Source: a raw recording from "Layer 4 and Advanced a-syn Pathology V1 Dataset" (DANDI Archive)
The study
Alpha-synuclein preformed fibrils, which seed Lewy-like aggregates, were injected into mouse primary visual cortex (V1), and neuronal calcium was imaged there in living mice months later. The files do not say which mice got fibrils and which, if any, were controls.

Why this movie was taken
It is one of many runs, with or without visual stimulation, collected to follow layer 4 activity 3-6 months after injection. This is a spontaneous run from live Scnn1a-Cre:GCaMP8s mouse 1152 at 4 months. Two-photon imaging shows GCaMP8s, a calcium indicator mainly in layer 4 excitatory neurons; it brightens when they fire and does not label aggregates. Left: fluorescence, fixed contrast. Right: same field, rise above each pixel's 30th percentile in this clip (dF/F), black 0% to white +70%; fine speckle is noise and embossed edges are tissue motion. The clip is 150 frames, 0-59.6 s, 0.4 s apart, each averaging 4 raw frames taken at 10 Hz, from raw frames 1181-1780 of 3000. It was resized, rigidly aligned (largest shift 1 px) and smoothed, so brief events are blurred; bleaching is uncorrected. Scale is not recorded; the view may be rotated or mirrored. The excerpt was not chosen for its content.

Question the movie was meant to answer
Without a recorded visual stimulus, which cells, if any, change in calcium signal, when, and are any changes isolated or shared?

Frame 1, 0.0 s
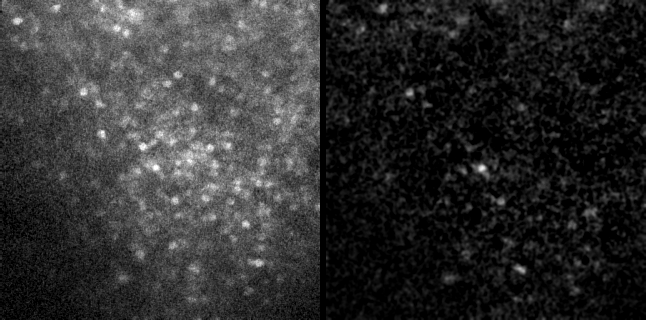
These are layer 4 excitatory neurons in the visual cortex of a living mouse, the cells that receive visual input from the thalamus and amplify it through synapses onto one another before passing it to upper layers. When one fires, calcium enters through voltage-gated channels, GCaMP8s binds it and brightens, and the signal fades as the cell pumps calcium out. Without a recorded stimulus, firing should come from ongoing thalamic drive, recurrent input and shifts in arousal, so this run asks whether cells fire singly or are recruited together. Fibril-seeded alpha-synuclein aggregates could alter that balance by disturbing synapses, but this mouse's treatment is unknown and aggregates are invisible here.

At this moment the network is mostly quiet, with sparse activity. Many somata crowd the middle of the field and are visible at rest, yet resting brightness also reflects indicator expression and focus, so it does not by itself mean firing. Relative to its own baseline, one neuron in the dense cluster is clearly raised, and a few scattered cells, including one below the cluster, are more weakly so. Most neighbours stay near baseline, which argues against a population-wide event now. The raised cell probably fired recently, though one frame cannot show whether its calcium is rising or decaying.

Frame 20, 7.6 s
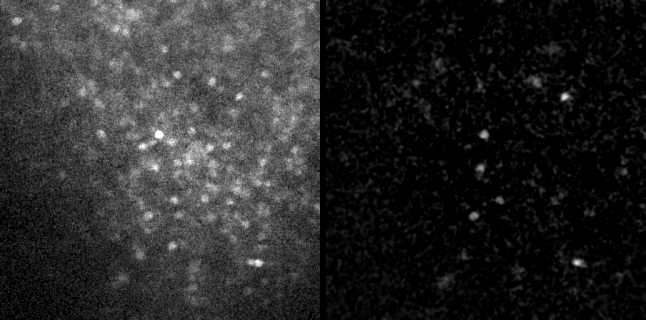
Individual layer 4 neurons are taking turns firing rather than being recruited together. The cluster neuron raised at the start was not simply decaying: it stays high for about six seconds and has weakened by 7.6 s. GCaMP8s decay after a brief burst is generally faster than that, so it probably fired repeatedly. A close neighbour rises by about 1 s, holds until about 4 s and is back near baseline now, so the two overlap but follow different courses.

The sharpest event comes at 4.4 s, when another cluster cell jumps by at least a quarter of its brightness in one 0.4 s step. It becomes the brightest soma in the field and is still climbing at 7.6 s. A step that abrupt fits a burst of spikes, and holding it for three seconds probably takes continued firing.

Other cells join separately. One low on the right side of the field builds to a peak near 6 s and stays high, one in the upper part climbs from about 2 s and is still high, a neighbour of it peaks near 6.4 s, and cells below the cluster strengthen around 5 s. Meanwhile, the cell farther below the cluster that was active at the start and one at the cluster's upper edge fade. Most somata stay near baseline throughout. This staggering suggests that each cell responds to its own mix of thalamic and recurrent input, though nearby overlaps could reflect shared input.

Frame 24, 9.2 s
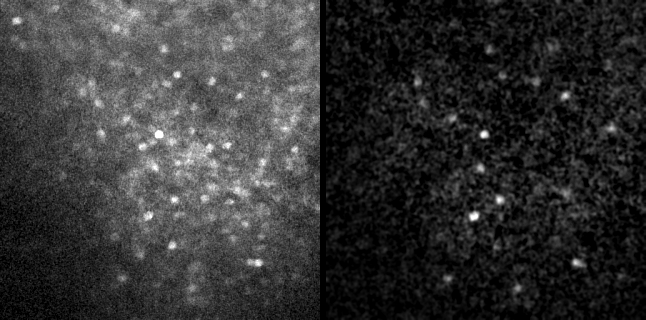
A few layer 4 neurons strengthen over about a second, as the tissue between them recovers from a dip. A cell below the cluster climbs sharply between 8.0 and 8.4 s and stays high, probably through continued firing. Its close neighbour climbs only from 8.8 to 9.2 s, while the brightest cluster cell strengthens from 8.0 s and then holds. By 9.2 s several scattered cells are faintly raised, and the upper-field neuron remains active.

The tissue signal was low from about 6 to 8 s and by 8.4–9.2 s is only back to the level of the first five seconds. It is therefore a recovery rather than a new network-wide rise. It could be calcium in the neuropil, the mesh of dendrites and axons, reflecting shared input or arousal, but a slight change in focus could also brighten cells and background together. The staggered individual rises are harder to explain by focus alone. Most somata still change little, so any recruitment is partial.

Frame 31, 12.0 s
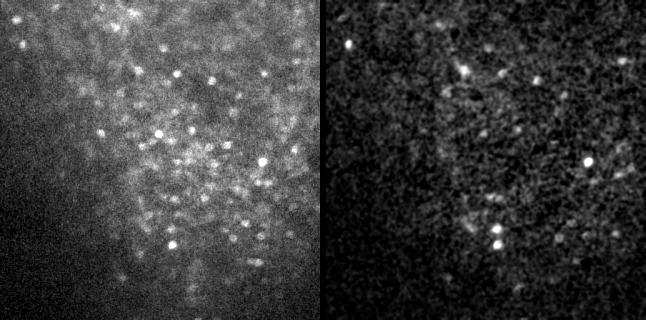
Activity passes to a different set of layer 4 neurons instead of spreading through the network. The two cells below the cluster fall to about half their peak by 11.2 s, and the brightest cluster cell eases more gently, so their firing has probably thinned while calcium is cleared. Meanwhile, a cell to the right of the cluster and another farther below it rise by 10.4 s, strengthen by 11.2 s and stay high, suggesting repeated firing. A distant upper-left cell, barely raised at 10.4–10.8 s, is strong by 11.2 s. Similar onsets in such widely spaced cells could reflect shared input or coincidence, as most somata do not join.

At 12.0 s several more cells appear abruptly. The strongest are one directly above the active cell far below the cluster, and one in the upper field with a short streak leading off its soma, perhaps a calcium-filled dendrite. The tissue signal reaches its highest level so far in the same frame, and the tissue shifts by a small fraction of a soma width. Shared input with neuropil calcium, or a focus change, could each contribute, so persistence is needed before calling all of these new firing. Even so, only a handful of cells jump, so this is not a population event.

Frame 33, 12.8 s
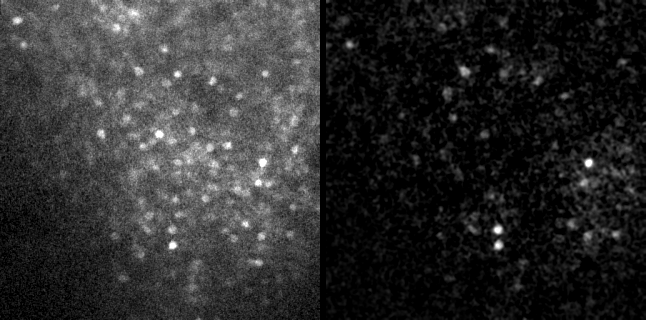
Layer 4 activity narrows again to a few strongly active neurons. The cell to the right of the cluster and two adjacent cells below it stay bright through 12.8 s, so their signals outlast the tissue lift and probably reflect continued firing. The upper cell of that pair joined its partner only at 12.0 s. The distant upper-left neuron dims steadily, as expected if its firing has thinned and calcium is being cleared.

The tissue signal that peaked at 12.0 s is gone by 12.8 s, yet the strongest cells that appeared with it remain clearly above their surroundings, including the bright upper-field cell. A focus change alone should have removed them with the lift, so these probably fired. Only some of the fainter newcomers vanish with the tissue and stay uncertain.

Beside the right-hand cell, a neighbour brightens by 12.4–12.8 s, within a faint local lift in the surrounding tissue. Shared local input, seen partly as neuropil calcium, is possible, but uneven tissue movement could also lift one side of the field.

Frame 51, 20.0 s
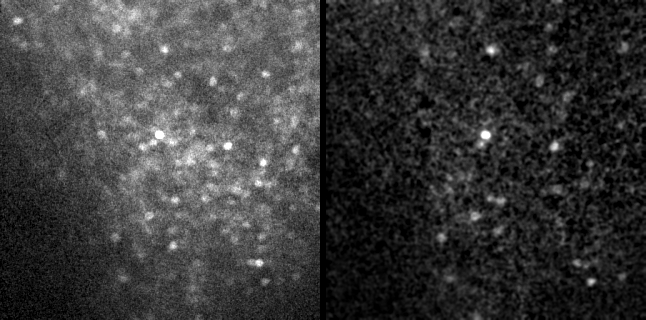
Layer 4 activity turns over again: one small set of neurons goes quiet while a different set takes up sustained firing. The two cells below the cluster and the right-hand cell fade through 14.0–16.4 s, consistent with firing thinning and calcium being cleared. A cell near the right edge is strong by 14.0 s, then declines over several seconds without recruiting visible neighbours.

Between 14.0 and 14.4 s the brightest cluster cell and a distant upper-field cell rise together, and both remain high to 20.0 s. That outlasts GCaMP8s decay after a brief burst, so both probably keep firing. The cluster cell had eased since its 8–11 s surge without returning to its level in the first four seconds, so it is renewing activity that never fully stopped. Their shared onset could reflect common input or chance. Another cluster cell climbs gradually from 16.4 s.

The tissue between cells is darkest near 16 s and lifts from 18.0 s, while these two cells remain active throughout, so their firing does not simply follow the background. The lift may be neuropil calcium or a slight focus change.

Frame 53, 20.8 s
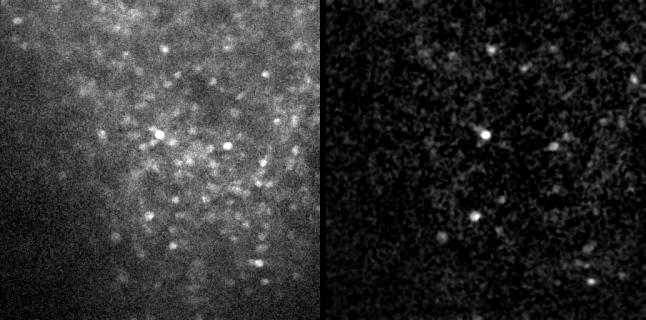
One layer 4 neuron below the cluster fires a new burst while the surrounding tissue quiets. It has been moderately raised for several seconds, jumps by 20.4 s and is still strong, though slightly lower, at 20.8 s. That fast rise fits a short burst of spikes, with calcium clearance perhaps starting as firing slackens. Its close neighbours stay weak or dim, so the burst does not visibly recruit them.

The tissue between cells darkens over the same interval, so a general brightening cannot explain this cell's rise. The lift of the preceding two seconds was therefore brief, whether it was neuropil calcium or focus.

The brightest cluster cell remains high, and a soma touching it becomes faintly raised by 20.4 s, which could be firing or spillover of its light. Its long-active upper-field partner weakens only slightly as the tissue dims, so this does not yet show that their drives have separated. A cell near the right edge appears only at 20.8 s and needs to persist before I call it firing.

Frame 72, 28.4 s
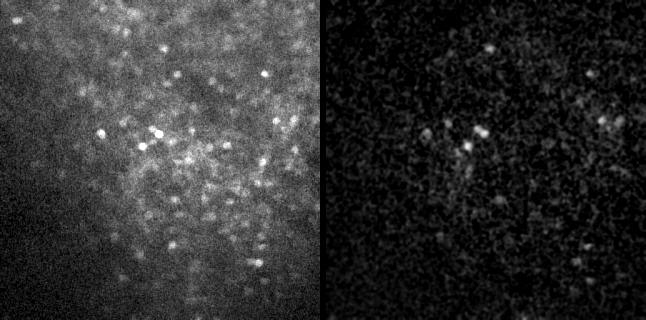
Layer 4 activity becomes locally clustered, as neurons beside the brightest cluster cell join it one after another. Its immediate neighbour is faintly raised at 22.0 s, strong from 22.8 to about 26.4 s, then fades. Another nearby cell rises by 24.0 s and stays active to 28.4 s, while the brightest cell weakens from 27.2 s. Their different courses argue against spillover of one cell's light. Recurrent excitation or shared thalamic input could produce this staggered overlap, but calcium timing cannot show that one cell drives another.

The burst below the cluster is largely gone by 23.2 s, consistent with calcium clearance, and the right-edge signal from 20.8 s falls away within a second, returning only weakly. A different cell toward that edge rises by 26.8 s, and a small lower-right group is moderately active around 25–27 s. At 22.0 s the whole tissue darkens, through reduced neuropil activity or focus, yet the brightest cell stays high.

The upper-field cell dims with the tissue at 21–22 s, recovers by 22.8 s and stays active until about 26 s, so it and the brightest cell overlap for more than ten seconds.

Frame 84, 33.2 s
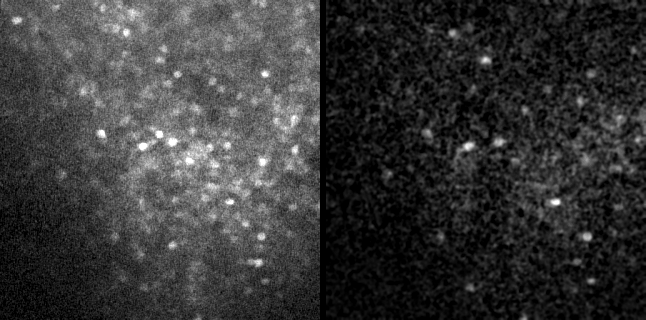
Layer 4 activity changes membership again: the brightest cluster cell's long surge eases and separate neurons start firing. It and its immediate neighbour weaken by 30.0 s, linger faintly and are low by 33.2 s, as expected if spiking thins and calcium is cleared. The brightest cell is still well above its level in the first four seconds, so its firing has probably thinned rather than stopped. The nearby cell active since 24.0 s dips around 31.6 s but strengthens by 32.4 s, probably renewing its firing as its neighbours quiet.

Toward the right edge, two adjacent cells overlap at 28.4–30.0 s, but one fades by 30.8 s and the other about a second later, so even close partners stop independently. A cell below and to the right of the cluster appears at 32.4 s and strengthens by 33.2 s, when a cluster cell, an upper-field cell and a lower-right cell also rise.

The right-side tissue lifts at 32.4–33.2 s, through neuropil calcium or focus. The strongest cells far exceed it, favouring real firing, though those new at 33.2 s still need to persist.

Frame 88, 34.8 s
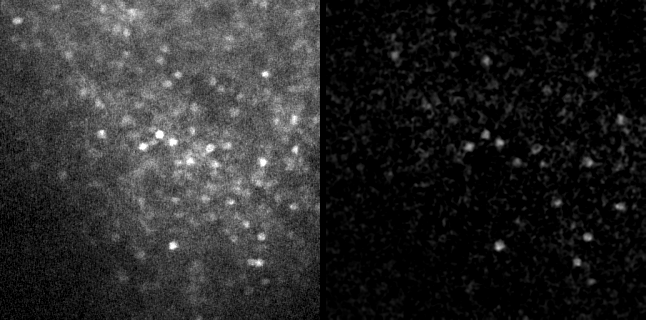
Layer 4 activity outlasts a quieting of the surrounding tissue, and a separate neuron well below the cluster starts firing. It is near baseline at 34.0 s, rises at 34.4 s and strengthens by 34.8 s as the tissue around it darkens, which favours a real burst over general brightening. A lower-right neuron also rises by 34.0 s and stays raised.

The cluster, upper-field and lower-right cells newly raised at 33.2 s persist, so they probably did fire. Two neighbouring cluster cells are strongest around 33.6 s and decline together, with another beside them rising only at 34.8 s. The cell below and to the right of the cluster stays strong to 34.0 s, then drops, as expected if spiking thins and calcium is cleared.

The tissue darkens widely from 34.4 s, ending the earlier lift. Reduced neuropil activity or a focus shift could explain this, and a focus shift would account for part of the shared dimming in these cells.

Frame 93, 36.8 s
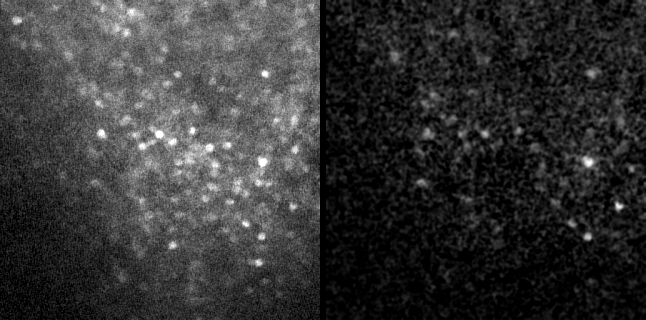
Layer 4 activity passes from the cluster to a few neurons on the right side of the field, with a brief overlap. The brightest cluster cell surges again, climbing by 35.2 s and holding to 36.0 s while the surrounding tissue is at its darkest. This favours a real burst over a general brightening. It then eases by 36.4–36.8 s even as the tissue lifts, as expected if spiking thins and calcium is cleared. The burst well below the cluster proves short, nearly gone by 35.6 s.

From 36.0 s, the cell to the right of the cluster and two lower-right cells rise within about a second. The first keeps strengthening to 36.8 s, while one lower-right cell peaks near 36.4 s and eases. Shared thalamic or recurrent input could explain the similar onsets, but the recovering tissue signal, from neuropil or focus, probably adds a little. Several cells left of the cluster also become faintly raised, which cannot yet be separated from this lift. Most somata still do not join.

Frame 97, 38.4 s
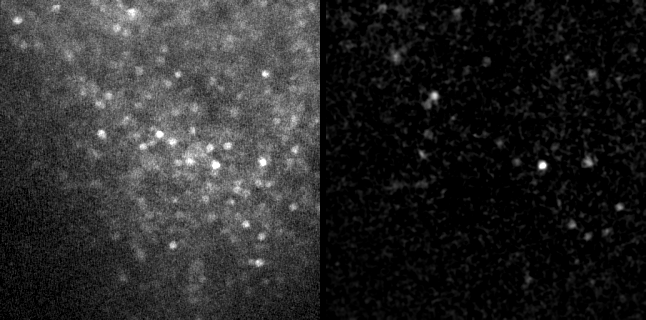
Layer 4 firing passes back into the cluster, where one neuron ramps up as the right-side cells quiet. This neuron, on the side of the cluster nearest the right-hand cell, is faintly raised at 37.2-37.6 s, strong by 38.0 s and brighter still at 38.4 s. A climb over about a second suggests accumulating spikes, probably a burst that is intensifying rather than a single spike. The surrounding tissue darkens sharply over the last two frames, so general brightening cannot explain it, and its close neighbours stay weak.

The right-hand cell and one lower-right cell decline, consistent with thinning firing and calcium clearance, while the other lower-right cell dims less. The tissue-wide dimming, from less neuropil activity or a focus shift, may exaggerate their loss.

Left of the cluster, one of two adjacent cells strengthens by 38.4 s despite that darkening, so it is probably firing. A separate cell below them appears at 37.6 s and is already fading, so even this local group does not fire in unison.

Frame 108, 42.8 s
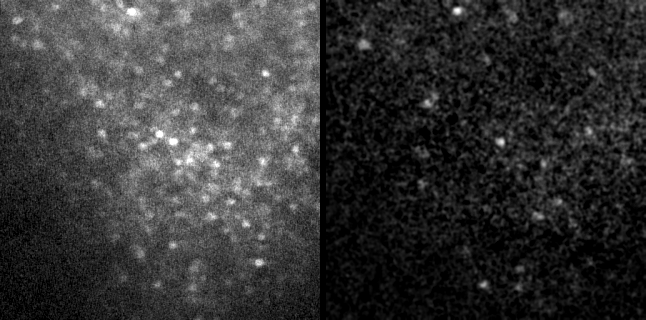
Layer 4 activity again passes between small groups, as one cluster neuron's burst winds down while scattered cells take over. The neuron that ramped up by 38.4 s stays strong to 40.0 s, then fades to a faint signal by 42.0 s, as expected if spiking thins and calcium is cleared. Another cluster cell, weakly raised for seconds, strengthens only by 42.8 s, so these neighbours do not share one time course.

Left of the cluster, the cell active at 38.4 s remains raised and its adjacent partner joins it by 42.4 s, so that by 42.8 s the two are about equally raised. Two cells near the lower edge are raised by 40.8 s and remain faintly visible through a deep tissue-wide darkening at 41.2 s, favouring real firing over background change.

That darkening, through reduced neuropil activity or focus, also dims most active cells. The lift by 42.0-42.8 s may exaggerate the growing upper-edge and upper-left signals, and two faint cells new below the cluster at 42.8 s need to persist.

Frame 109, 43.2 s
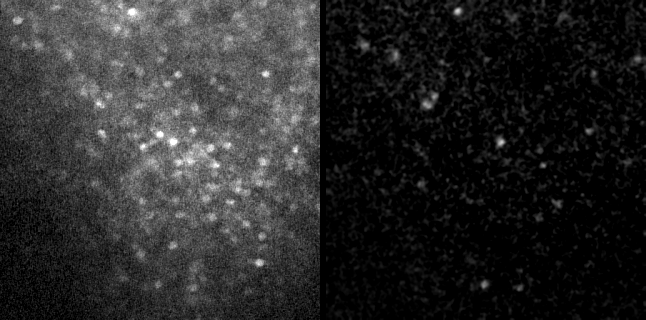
Layer 4 firing stays sparse and continues in a few neurons as the surrounding tissue quiets. The cluster neuron that strengthened by 42.8 s stays raised at 43.2 s despite widespread darkening, as does one of the two cells near the lower edge, with its companion fainter. This favours calcium from real firing over a general lift. The upper-edge cell also persists but weakens, so the earlier lift probably exaggerated its growth.

Left of the cluster, both adjacent partners are still raised, so their activity overlaps. In the upper left, one cell dims while a neighbour that was active around 36–40 s stands out again against the darker tissue, probably the start of another burst. A faint cell at the right edge also appears, but needs to persist.

Of the two faint cells below the cluster, one is almost gone and the other is weak, so neither shows clear sustained firing. Reduced neuropil activity or a focus shift could explain the shared dimming.

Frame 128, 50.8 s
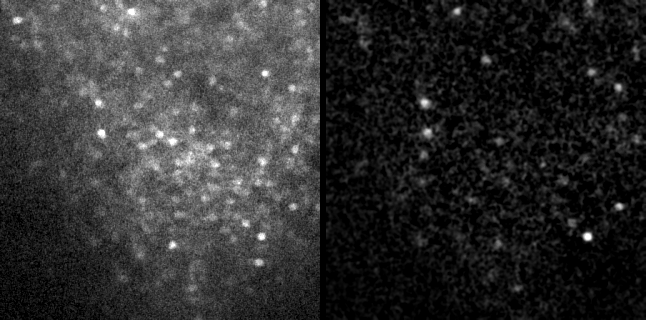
Layer 4 firing shifts to a small lower-right group, then extends to widely separated neurons without becoming a population event. At 45.6 s one lower-right cell is strong, but embossed edges and a patchy tissue lift show that the brain has moved. By 47.2 s the tissue is darker, yet that cell, a close neighbour and a third toward the right edge are all bright, favouring real firing. The first then fades, as expected if spiking thins and calcium is cleared. The neighbour dips and is stronger again by 50.8 s, so it probably renews its firing, while the third stays raised. Recurrent or shared thalamic input could recruit them together, but each keeps its own course.

Left of the cluster, one cell is faintly raised at 48.4 s and another, at or beside the earlier active pair, joins by 49.6 s; both strengthen by 50.8 s. An upper-right cell also appears by 49.6 s and persists. The cluster neuron briefly rebrightens at 45.6 s, then weakens.

The upper-edge cell recovers by 47.2 s, so its earlier weakening was not the end of its activity.

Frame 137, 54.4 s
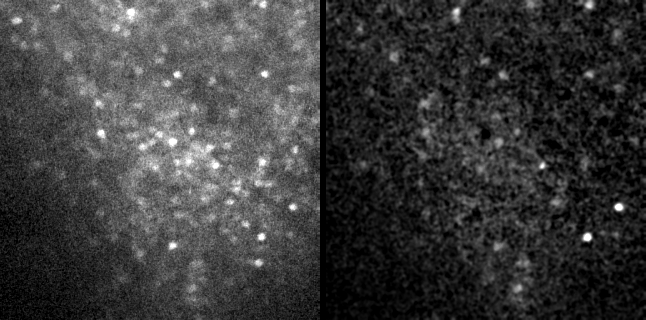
Layer 4 activity concentrates in the lower-right group while the cells left of the cluster weaken. The lower-right neighbour stays strong throughout, and the third cell of that group, toward the right edge, strengthens by 52.0 s and holds. Sustained signal this long needs continued firing, so the two now overlap for seconds, perhaps through shared or recurrent input. The pair left of the cluster fades together between 51.2 and 52.0 s, even as the tissue lifts slightly, consistent with both cells' firing thinning and calcium being cleared, though the upper one stays moderately raised.

A neuron on the right side of the cluster switches on by 51.6–52.0 s and stays raised to 54.4 s with little clear recruitment beside it. The upper-edge cell also strengthens by 52.0 s, when a second, distant cell at that edge turns on strongly and stays high.

At 54.4 s the central tissue lifts, yet the brightest cluster cell appears darker than its own baseline. That baseline was set by its long activity, and the cell is falling toward its level in the first four seconds. Its firing has therefore probably stopped or nearly stopped, which shows now because its surroundings brighten. The cells newly raised near the lower edge need to persist.

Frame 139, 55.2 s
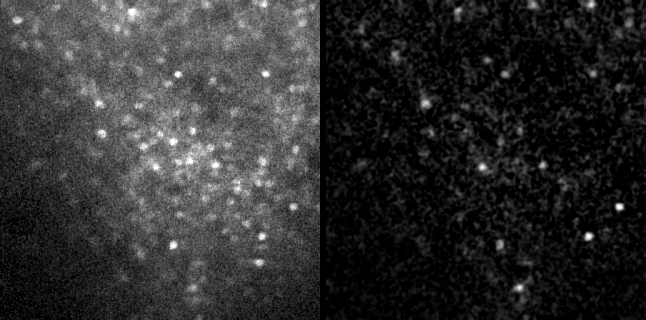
A neuron on the lower-left side of the layer 4 cluster starts a new burst while the tissue around it quiets. It is barely above the tissue at 54.4 s, clear by 54.8 s and stronger at 55.2 s. This climb over less than a second, against a darkening background, favours calcium entering with several spikes over a general lift. Its close neighbours stay weak, and the neuron on the right side of the cluster dims over the same interval, so the two do not share one course.

Left of the cluster, the upper cell strengthens by 55.2 s as the one below it weakens, so that area is active again in part. The two lower-right neurons remain strong, which needs continued firing.

Near the lower edge, one newly raised cell persists and sharpens, so it probably did fire, while its companion fades with the tissue and may have been mostly the lift. That lift was brief, whether from neuropil calcium or focus.

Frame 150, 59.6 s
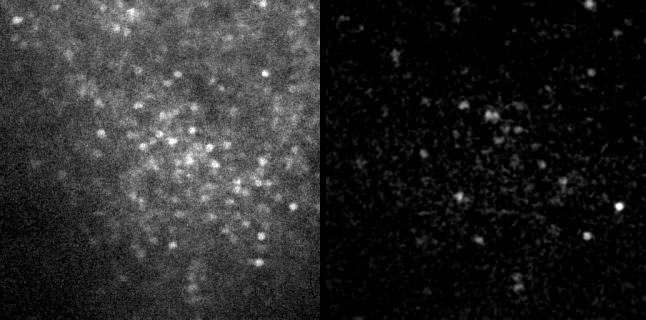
Layer 4 firing moves on once more, and the clip ends with most somata near baseline. The lower-left cluster neuron's burst proves short, weakening by 56.8 s and almost gone by 58.0 s. A neuron farther below it and one at the cluster's upper edge appear at 56.0 s, strengthen by 56.8 s and outlast the brief tissue lift, favouring real firing. Two adjacent upper cluster cells rise during that lift, dip, then strengthen in quieter tissue at 58.8 s, probably a renewed burst.

The lower-right partners separate: one weakens after 56.8 s while the one nearer the right edge stays strong, so overlap did not mean one shared drive. The lower-edge cell fades by 56.8 s, and the second upper-edge cell stays high until about 59 s.

The brightest cluster cell is back by 57.6 s at the level it had in the first four seconds, so it has quieted after roughly fifty seconds of raised, fluctuating calcium.

Across this minute, activity is mostly staggered, with partial local overlap. The widest overlap comes at 56–58 s, when about 20 of some 120 tracked cells are raised together, but independent bursts could produce that many by chance, so there is no clear population event.

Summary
Layer 4 excitatory neurons receive thalamic input and excite one another; firing admits calcium, which GCaMP8s reports until it is cleared. Over this minute, small, changing sets of neurons were active while most stayed near baseline. One cluster cell was raised at 0.0 s, and others joined separately by 7.6 s. The most striking was the brightest cluster cell, which jumped abruptly at 4.4 s and returned to its starting level only by about 57.6 s. It surged near 8–11 s, for over ten seconds from 14.4 s, and again at 35–36 s. Its neighbours joined in turn at 22–28 s. Several cells appeared together at 12.0 s as the tissue signal peaked; the strongest outlasted that lift and probably fired. Activity then passed to right-side cells (36–37 s), back to the cluster (38–40 s), to cells left of it and at the edges (41–43 s), and to a lower-right group (46–55 s). Long episodes probably reflect repeated spiking, and fades reflect thinning firing plus calcium clearance.

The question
The movie answers this partly. It shows clearly that calcium rises in scattered neurons without a recorded stimulus, at different times, mostly staggered, with local overlap. Two cells below the cluster and one to its right were raised at 12.8 s; another set, including three cluster cells, at 34.8 s; cells left of the cluster, one within it and one at the upper edge at 43.2 s; and a cell toward the right edge was strongest at 59.6 s. Of about 120 cells that changed, at most 22 were raised at once relative to nearby tissue. Shifting each cell's activity independently in time gives up to about 24, so no overlap exceeded chance, and nearby pairs were no more correlated than distant ones. In another spontaneous run from this mouse the same count did exceed chance, though tissue brightness also swings more there. Tissue-wide changes are removed by this comparison and leave faint shared signals uncertain. Overlap cannot show connection, and nothing here identifies an effect of alpha-synuclein.

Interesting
First, neurons re-engage with changing company. The cell called separate at 34.8 s appears to be the lower of the pair active at 12.8 s, now without its partner. Neighbours may share input only at times. I am fairly confident of the position match, less of the cause. Correlations across all 3000 frames, compared with time-shifted data, would test it.

Second, the brightest cluster cell held raised calcium for about fifty seconds, declining unevenly after about 43 s. Repeated firing is likely, but impaired calcium clearance is possible. In layer 2/3 of another fibril-injected model, calcium events were larger but decayed normally (PMC8643497), which favours firing, though layer 4 may differ. Cell-attached recording during imaging could separate these, and comparing treated with control mice would test any link to pathology.

Third, the surrounding tissue dims and brightens together across the field while some somata stay high, as at 34.4–35.6 and 41.2 s. These swings do not track sideways brain movement. In layer 2/3, neuropil calcium is coherent over at least 200 µm (PMC5519560), so shared neuropil activity, perhaps with arousal, is plausible, but focus shifts remain possible. Imaging a calcium-insensitive red marker alongside pupil and running measurements would distinguish them.

